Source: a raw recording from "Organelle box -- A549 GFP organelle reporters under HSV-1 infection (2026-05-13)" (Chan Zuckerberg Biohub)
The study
Live A549 human lung adenocarcinoma cells, each well carrying one of eight GFP-tagged organelle markers, are filmed uninfected or with mCherry-tagged herpes simplex virus 1 (HSV-1) at MOI 3, on a spinning-disk confocal.

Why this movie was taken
It is one of 16 fields of infected well C5 with the RAB11A marker; uninfected control well D5 has 9. The collection records organelles, cell shape, nuclei and virus signal together over time. Nobody chose this field for what it shows, and it may be uneventful. Four panels show the same field: top left, GFP-RAB11A (recycling endosomes), maximum projection that may not span the cells' whole depth; top right, label-free phase, one plane; bottom left, the virus's mCherry, which fills infected cells, one plane; bottom right, Hoechst (DNA), one plane. There are 8 frames, at 0, 3, 6, 9, 12, 15, 18 and 21 h after virus was added; 0.352 µm per pixel. Cells can move, divide or detach unseen between frames. Fluorescence has fixed contrast and gamma 0.7, and the brightest parts can saturate. Bleaching, drift and focus are uncorrected. Fields of one well may overlap and are not independent replicates.

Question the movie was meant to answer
Do the RAB11A signal, cell shape, nuclei and virus mCherry change over 21 h after virus is added, and if so, when and in which cells?

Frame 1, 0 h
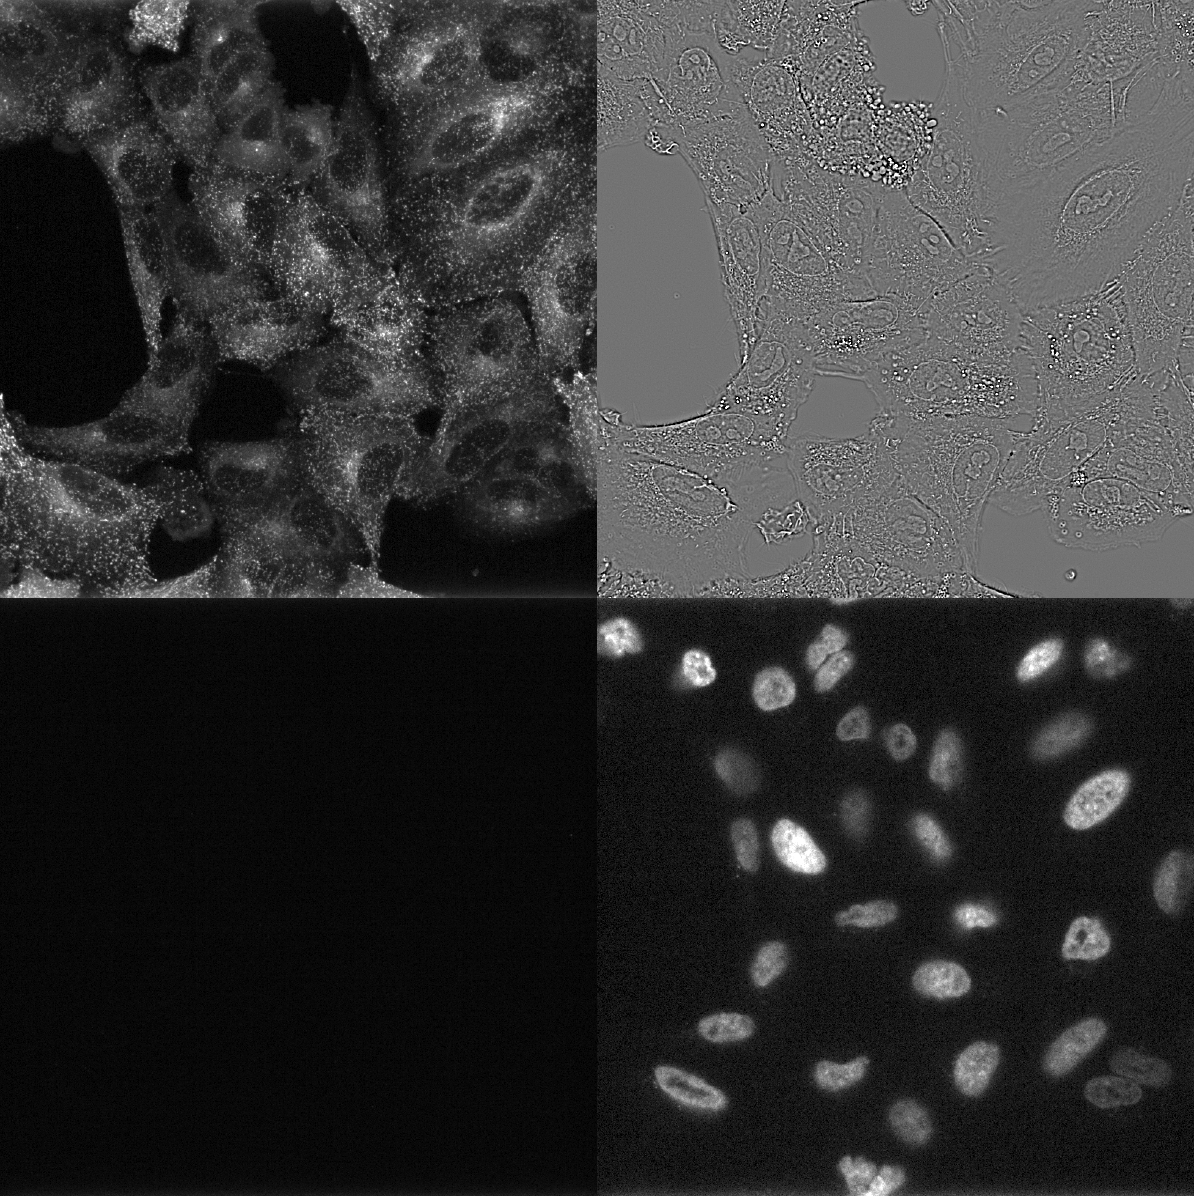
These A549 cells, a lung adenocarcinoma line, form an incomplete epithelial sheet whose recycling system is visible through GFP-RAB11A. RAB11A is a small GTPase on recycling endosomes; in other work it directs internalised receptors and membrane from a compartment near the centrosome back to the plasma membrane. HSV-1 delivers its genome to the nucleus, where it transcribes, replicates and packages DNA, then buds and acquires its final envelope from cytoplasmic membranes, to which endocytic and recycling compartments may contribute. The experiment asks whether this traffic, cell shape and nuclei change as infection proceeds.

At 0 h the recycling system looks like that of resting cells: RAB11A marks many separate puncta scattered to the cell margins, with denser clusters beside many nuclei, probably the pericentrosomal recycling compartment. Marker level varies between cells. The cells are spread and attached, with gaps in the sheet, and phase shows nucleoli in many nuclei. Most nuclei are smooth ovals with textured chromatin, but a few are lobed or irregular, and one group of cells near the upper gap is packed with refractile granules or vesicles, so some heterogeneity or stress precedes infection. No cell shows viral mCherry, as expected before viral gene expression; this cannot tell which cells have taken up virus.

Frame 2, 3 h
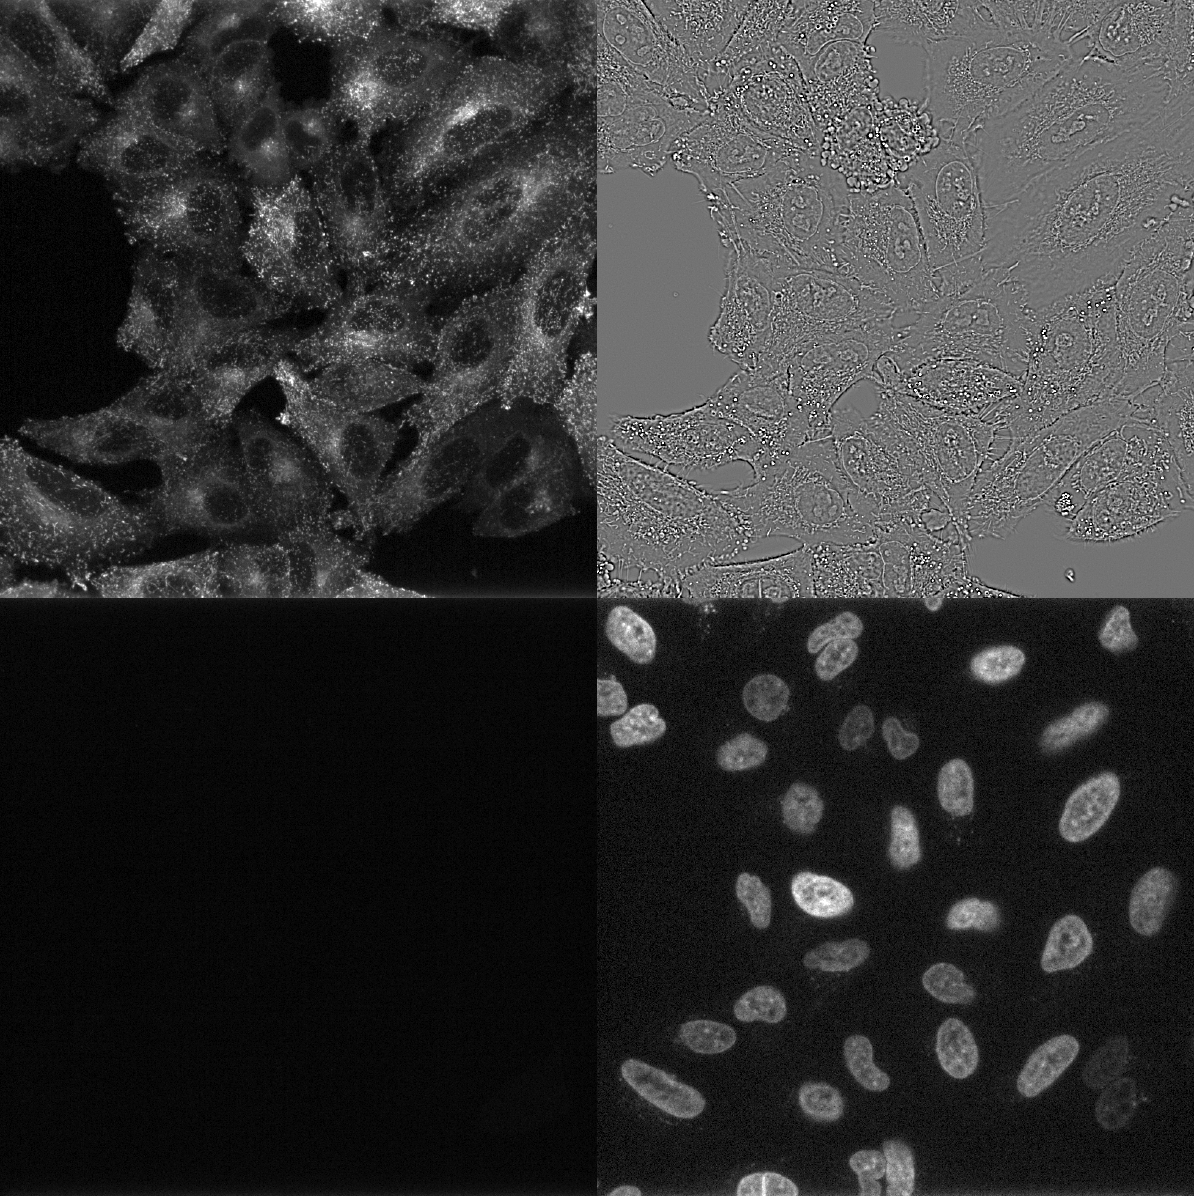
The cells are still crawling and spreading as attached, healthy-looking epithelium, while viral gene expression is just becoming detectable in one of them. Over these 3 h they rearrange at the free edges, and the upper gap and the small central gap narrow as neighbours extend into them, as migrating A549 cells ordinarily do; uninfected fields of this experiment close their gaps in the same way. RAB11A still marks scattered peripheral puncta and juxtanuclear clusters, so recycling membranes keep their overall organisation despite shifts in individual cells.

Several nuclei look broader and smoother than before, including the indented one toward the right edge. Cell flattening could explain this, but a better focal plane would also sharpen their outlines, so it is not evidence of viral replication compartments. The refractile, granule-packed group beside the upper gap persists. mCherry barely above background fills the outline of the cell with two dim nuclei at the lower right, so its reporter is already being made. No other cell is detectable; in other work most cells infected with an mCherry HSV-1 switch on their reporter between about 1.5 and 5 h (PMC5671993), so infection may be proceeding unseen in the rest.

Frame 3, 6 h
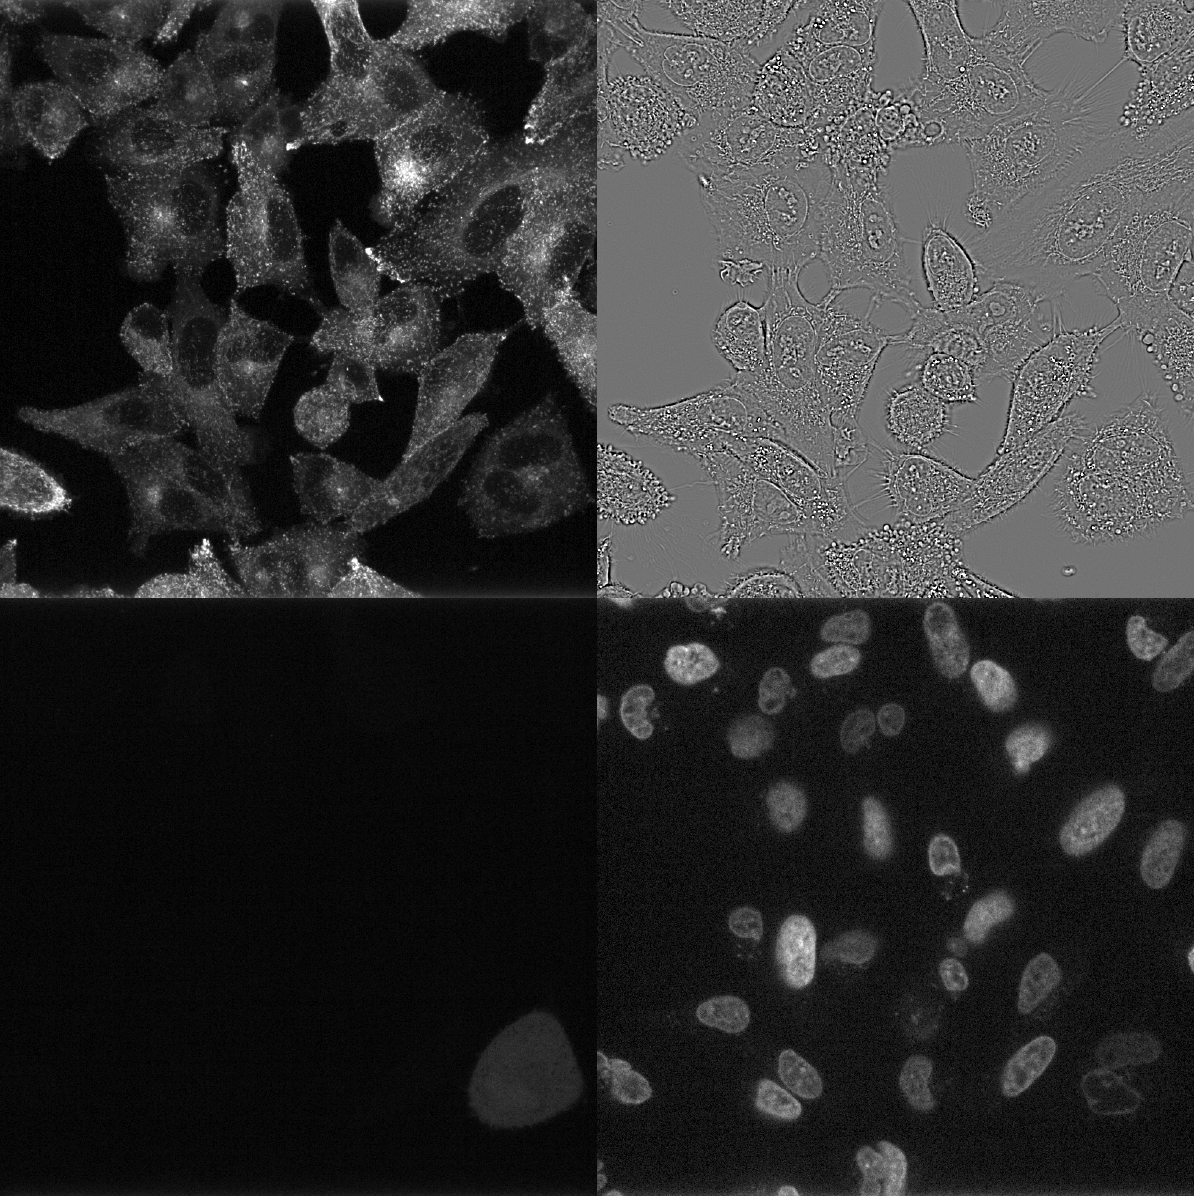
Viral gene expression is now clear in one cell, while much of the sheet loses its spread shape. mCherry fills a single outline at the lower right enclosing two nuclei, so this is probably one binucleate cell; two cells near the top show only a trace. The binucleate cell's lower nucleus is now a thin Hoechst rim around a dim interior, as expected if viral replication compartments push host chromatin outward. Both its nuclei were already dimmer than their neighbours' at 0 h, however, so dimness alone is not a viral effect.

Elsewhere, cells with little or no mCherry contract, leaving wide gaps and retraction fibres; the area covered by cells falls from about 84% to 70–75%. Several round up, and some nuclei become small and rim-stained. Uninfected fields keep spreading and closing gaps over the same hours, so an early effect of infection on adhesion or actin is likelier than general culture stress, although a difference between wells cannot be excluded. The mCherry-positive cell stays flat, so rounding and reporter level are not tightly linked.

RAB11A persists as puncta and juxtanuclear clusters, with bright patches at some retracting edges. There, contraction may simply crowd or thicken the recycling membranes.

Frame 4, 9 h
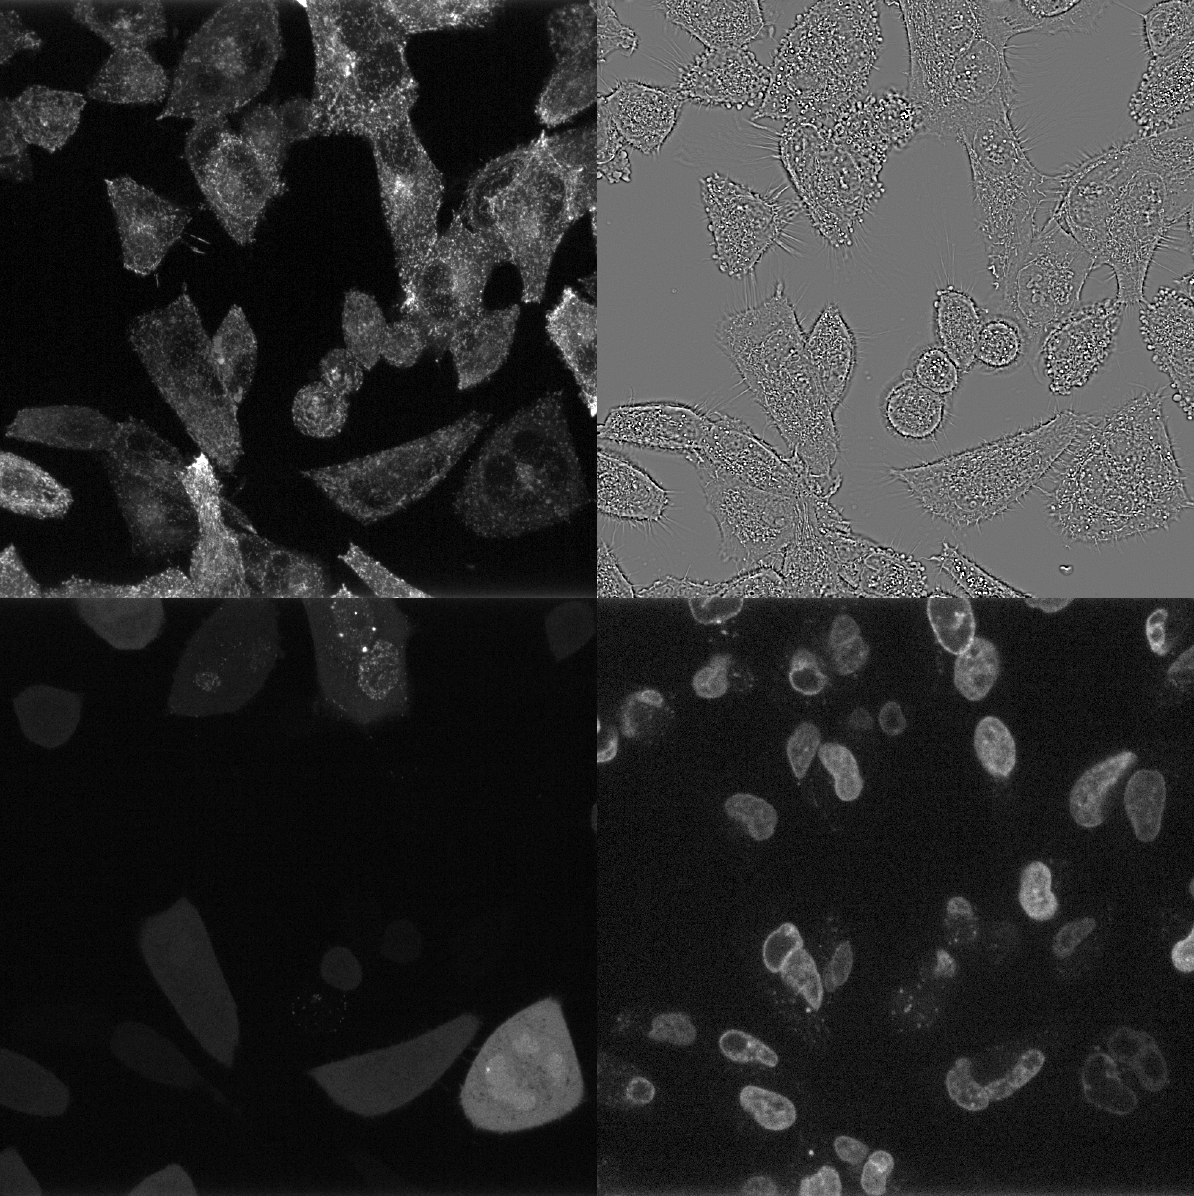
Viral gene expression has spread from one clearly positive cell to many. Dim mCherry now fills cells along the top, left and centre, about a third of the cell area, and the binucleate cell has brightened, with more signal over its nuclei than its cytoplasm. Appearance over one interval fits staggered progression of the initial MOI 3 infection, without requiring a second round; in other work reporter onset varies by more than 3 h between cells infected together (PMC5671993). The lower-left-edge cell, contracted but negative at 6 h, is now positive, so infection becomes a likelier cause of its early contraction. One rounded central cell is different: it carries mCherry puncta inside and along its edge, with little diffuse signal.

Gaps widen as cells pull in or round up, leaving fine retraction fibres. More nuclei show Hoechst rims around dim interiors, consistent with chromatin displaced by replication compartments. At the top, two cells have speckled mCherry in a nucleus, possibly viral protein at assembly or replication sites. Two elongated positive cells each appear to hold two nuclei; fusion is possible, but overlap would look similar.

RAB11A looks finer and less clustered in several positive cells, yet the brightest keeps its cluster between nuclei, so recycling membranes do not disperse uniformly.

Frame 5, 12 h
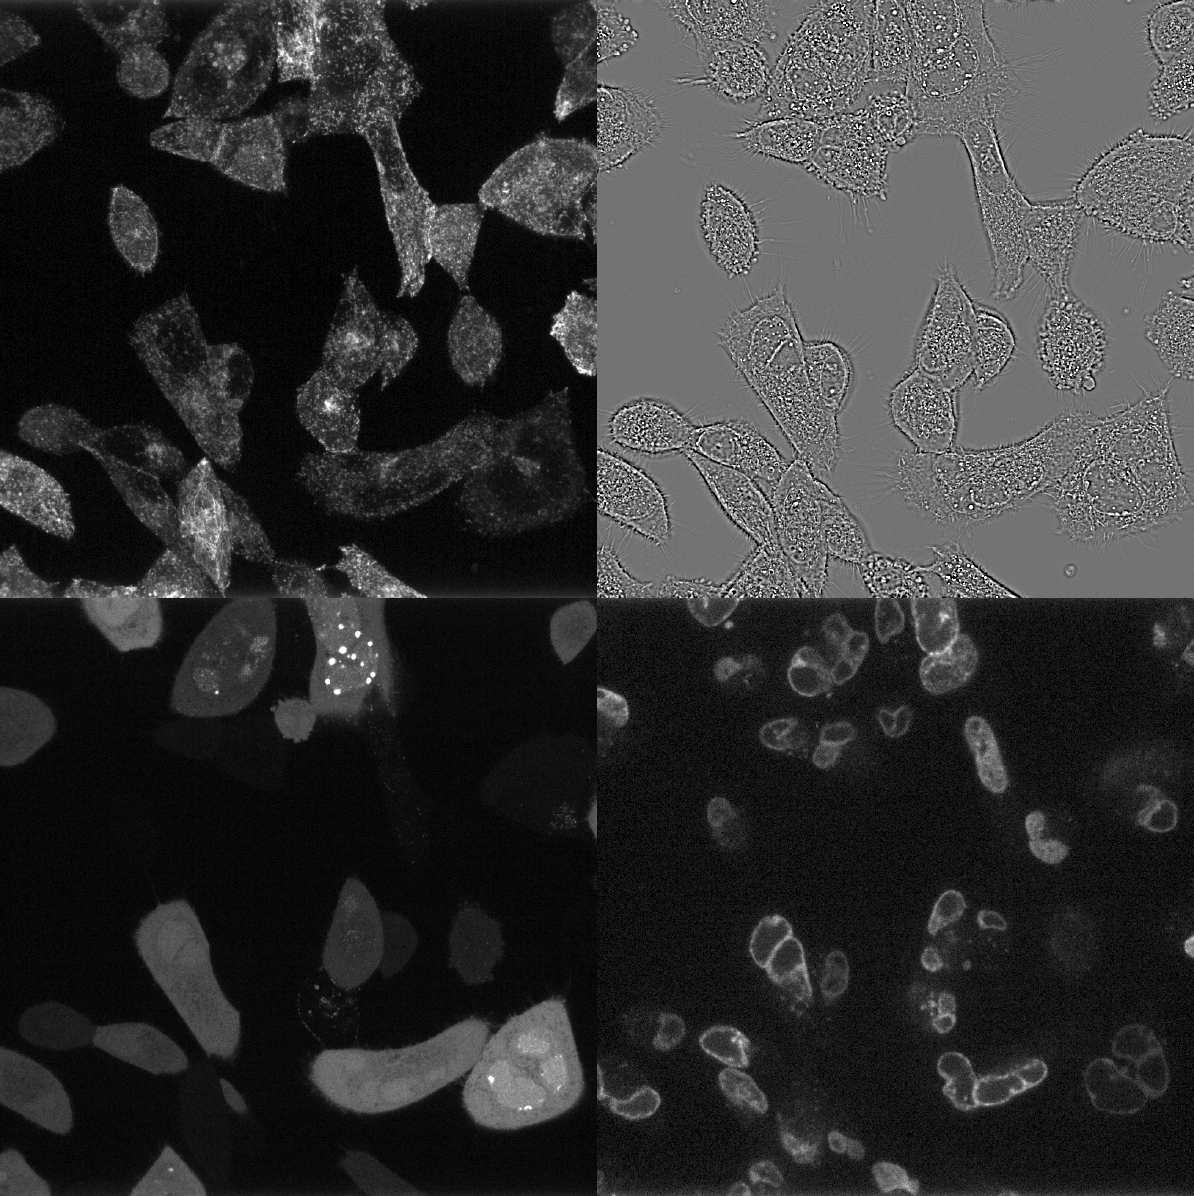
Infection now enters a strongly productive-looking phase in many cells, with viral expression and nuclear remodelling advancing together. mCherry has risen about fourfold in the central-left cell and in the elongated cell beside the binucleate one. Their nuclei, of which only the upper one in the central-left cell was clearly hollow at 9 h, now show Hoechst rims around dim interiors, probably because expanding replication compartments push chromatin outward. Weakly positive cells near the upper right still have filled nuclei, but some faint cells further left already show rims, so the coupling is loose. In the top cell, nuclear speckles have given way to about a dozen large mCherry foci, possibly accumulating viral protein, although the nucleus carrying most of them is still filled with chromatin.

Contraction is not one-way: some of the rounded central cells have respread, so their rounding was reversible, and two of them now appear to share one mCherry outline holding two nuclei, by merging or by overlap. Cells at right narrowed and separated.

RAB11A puncta look sparse in strongly positive cells, yet juxtanuclear clusters persist, and they sharpen in the central cells. A bright, weakly infected lower-left cell shows linear RAB11A, perhaps microtubule-aligned tubules or membrane folds.

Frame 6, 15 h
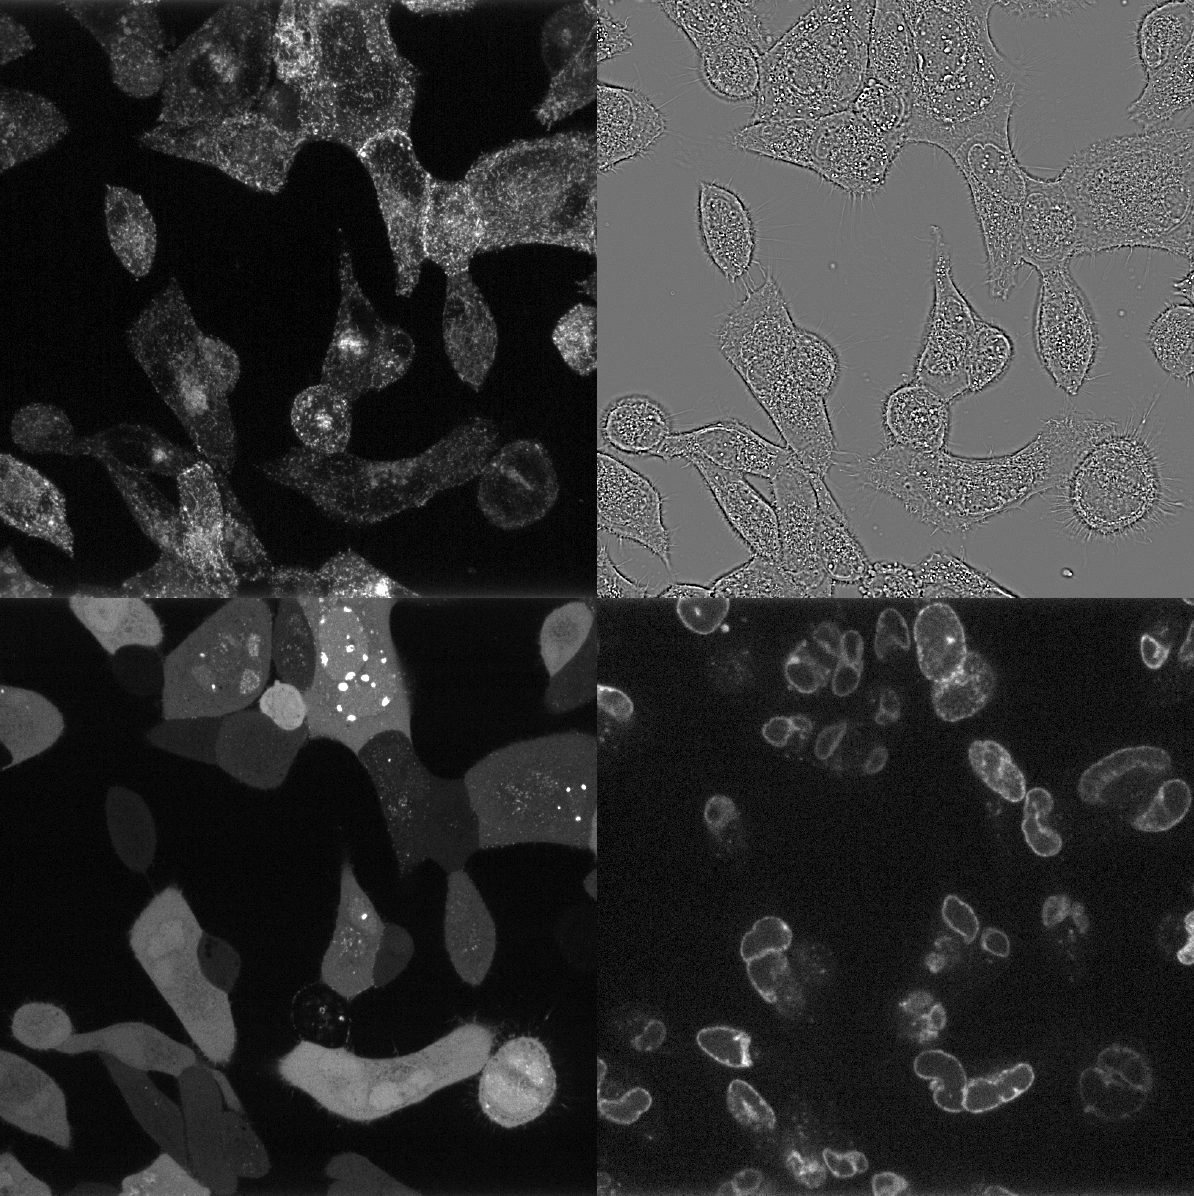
Infection is catching up in the late cells, while the earliest one begins to lose its spread form. mCherry now fills the bridging cells at upper right, the large cell beside them and the isolated cell at left. Of the two bridging nuclei, filled with chromatin at 12 h, the lobed right one now shows a clear Hoechst rim, consistent with expanding replication compartments; the left one has gained only an edge and stays mostly filled. The large cell has also gained bright mCherry foci, perhaps concentrated viral protein.

The binucleate cell has rounded, leaving radial retraction fibres, but its nuclear rims and diffuse mCherry remain, so it has not visibly lysed. Its RAB11A forms a bar in the cleft between the nuclei, probably recycling membrane confined there. Meanwhile the right-hand cells have respread and rejoined, with RAB11A lining their contacts, so infection does not impose steady contraction.

The rounded central cell still has mCherry puncta inside and along its edge with little diffuse signal, possibly particles acquired from neighbours or an infection of its own that makes little soluble reporter. Juxtanuclear RAB11A becomes more prominent in the central cell touching it and in the central-left cell, while the linear lower-left pattern has become granular.

